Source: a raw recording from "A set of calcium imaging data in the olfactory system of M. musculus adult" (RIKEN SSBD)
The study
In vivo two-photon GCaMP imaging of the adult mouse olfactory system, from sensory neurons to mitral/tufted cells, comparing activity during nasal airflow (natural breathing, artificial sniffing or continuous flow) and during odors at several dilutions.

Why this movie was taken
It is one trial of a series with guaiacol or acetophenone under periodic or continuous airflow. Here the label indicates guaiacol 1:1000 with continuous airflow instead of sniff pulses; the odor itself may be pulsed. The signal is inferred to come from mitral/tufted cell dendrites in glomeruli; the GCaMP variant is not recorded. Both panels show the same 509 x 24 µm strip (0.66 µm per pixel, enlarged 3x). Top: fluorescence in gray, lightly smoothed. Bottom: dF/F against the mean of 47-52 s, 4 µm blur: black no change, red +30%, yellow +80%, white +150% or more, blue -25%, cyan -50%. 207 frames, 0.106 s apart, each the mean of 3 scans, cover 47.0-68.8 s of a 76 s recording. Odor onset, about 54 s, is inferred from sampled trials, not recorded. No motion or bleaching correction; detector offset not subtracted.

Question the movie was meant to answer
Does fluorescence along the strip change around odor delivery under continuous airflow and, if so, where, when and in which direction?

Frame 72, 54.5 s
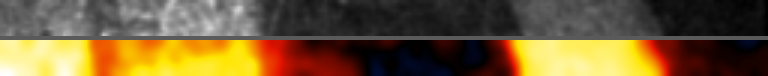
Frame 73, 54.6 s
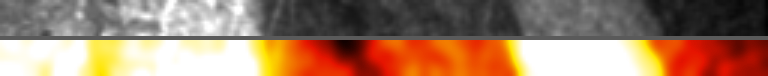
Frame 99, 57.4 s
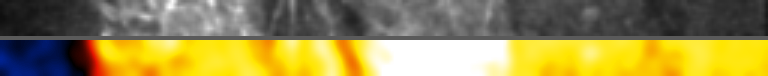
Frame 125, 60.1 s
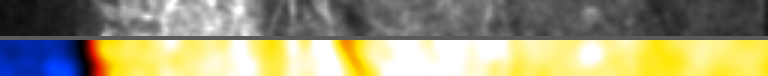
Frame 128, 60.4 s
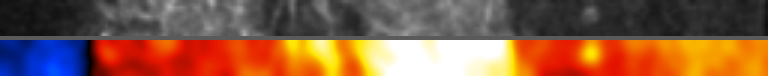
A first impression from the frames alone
The first glomerulus to respond leaves the response while the odor pulses continue. Seen: the end patch leads by about 0.1 s and exceeds +100% at once. It falls in small steps to baseline by 56.5 s and goes below it, while tissue across a sharp border pulses strongly for nearly four more seconds. It shows no visible rebound when its neighbours quiet and eases only slightly at the end. Inference: the earliest and perhaps most sensitive input may be the fastest to desensitize, or enter depolarization block at high effective concentration. Strong intraglomerular inhibition could also shut it down. Such a code would make a glomerulus report onset only, and its silence would then carry information about concentration.

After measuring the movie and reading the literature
A smell-processing unit fires once, then goes quiet
In a mouse's brain, one small smell-processing unit responds strongly when an odor arrives but falls silent within about two seconds while most of its neighbors keep responding, and with a second odor the same unit keeps pulsing while other units fall silent.

The mechanism is untested: no dilution, sensory-terminal or electrical data are here. What is seen is clear. During six seconds of pulsed guaiacol, the end patch rises more than fourfold within two to three frames, decays with a time constant of 0.8 s, reaches baseline at 56.5 s and later falls to half of it. Four of the other five patches keep following the pulses; the fifth stays high but hardly pulses. Averaging three scans limits timing to about 0.1 s but cannot create this decline, and lateral motion is negligible in five of five movies. Its lead is real over three patches but under one frame over two others.

The end patch shuts down in 3 of 3 guaiacol movies and 0 of 2 acetophenone movies. Patch C follows guaiacol in 3 of 3, but under acetophenone shuts down fully in 1 of 2 and partly in the other. Patch T shuts down in 2 of 2 acetophenone movies and 0 of 3 guaiacol movies. The shutdown therefore belongs to a patch-odor pairing, not to a fragile or damaged place. These are three patches, two odors and probably one animal.

The idea that the earliest patch leaves first is only a tendency. Under acetophenone the end patch starts within 0.01 s of the earliest excited patch in both movies and pulses to the end; under guaiacol patch P trails it by 0.02 s and also persists.

Periodic clean air probes the silent state. In the one periodic guaiacol movie, the end patch loses its air pulses until about 64 s, then regains them at twice their former size. C does similarly after acetophenone, at a new phase, but T does not: 2 of 3 shutdowns. Against a special link, bright patch B also loses its air pulses after guaiacol although it never shut down. Lost sensory drive fits the rapid, odor-specific collapse best; inhibition remains a serious rival. Block of the dendrites themselves fits poorly, since calcium falls below baseline (inference).

The nearest opened paper images glutamate on mitral/tufted dendrites and finds input adaptation over successive inhalations, strongest at high concentration. Lecoq and colleagues (2009), not openable, are cited as finding fast peripheral adaptation at high concentration. A competing study favors inhibition and says its cases are not rapid adaptation. Left as new are the near-complete loss within about three pulses, the swap between odors, and the enlarged return, each on few cases. The record has no paper and the likely source was not found. Imaging sensory terminals across dilutions, with periodic clean air afterward, would decide between input and inhibition.

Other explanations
1. Inhibition within or between glomeruli, about 30%. FOR: E goes below baseline; B is suppressed by acetophenone; B and T also lose airflow pulses after guaiacol without having shut down, as shared inhibition could produce; PMC11908152 attributes non-monotonic high-affinity glomeruli to inhibition. AGAINST: silence outlasts the odor by about 4 s; dendritic calcium suppression nearly always came with reduced glutamate input in PMC8059884.

2. Depolarization block of the mitral/tufted cells themselves, about 10%. FOR: tonic plateau at onset. AGAINST: sustained depolarization would be expected to hold calcium above baseline, but it falls to half; inference.

3. Motion, bleaching, clipping or damage, under 3%. AGAINST: small shifts in 5 of 5 movies, full response of the same patch with acetophenone in 2 of 2, repeat in 3 of 3 guaiacol movies. Axial movement is untested but would not be odor- and patch-specific with this sharp border.

4. Odor delivery ceased, under 1%. AGAINST: other patches pulse to about 60.3 s.

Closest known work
Nearest opened: PMC8059884 (opened, passages). Glutamate signals onto mitral/tufted dendrites over successive inhalations facilitate, adapt or are suppressed; adaptation greatest at 10x concentration; suppression of dendritic calcium matched by the glutamate signal. Same: glomerulus- and odor-specific loss over successive pulses. Left as new here: near-complete loss within about three pulses, the swap between two odors on the same patches, and loss and return of clean-air pulses, none seen in the passages read.

Lecoq, Tiret and Charpak 2009 (PMC6666444): not openable, possibly closer. Known only through citing papers: fast, peripherally mediated adaptation of the glomerular response at high concentration in anesthetized rats.

PMC11908152 (opened, passages): high-affinity glomeruli most often non-monotonic, attributed to inhibition and said not to be rapid adaptation. Rival.

PMC4585128 (opened, passages): habituation after 30 s odor in mitral/tufted GCaMP2, traced to reduced peripheral input; slower.

PMC7198493 (opened, passages): OMP-null receptor neurons silenced by sustained depolarization, also with mechanical puffs; mutants, Het cells resist.

PMC5890244 (opened, passages): early stereotyped transient to the strongest ligand; first sniff only.

PMC12236928 (opened, passages): earliest glomeruli preserved across concentrations; does not describe their loss over pulses.

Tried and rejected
Motion, duplicates, clipping, black floor, a faulty patch: rejected. Earliest is always first to leave: rejected by E under acetophenone and P under guaiacol. A secure 0.1 s lead over all neighbors: not supported over P and B. Airflow-pulse loss as a mark of shutdown: rejected, since B in 143 loses them too. No rebound at all: holds in 141 to 65 s, fails under periodic airflow in 143. Phase does not separate airflow from residual odor for E. Exponential fits to E's acetophenone offset did not converge and were not used. The half-time of B in 138 and 139 is not meaningful, as B is suppressed or already pulsing.

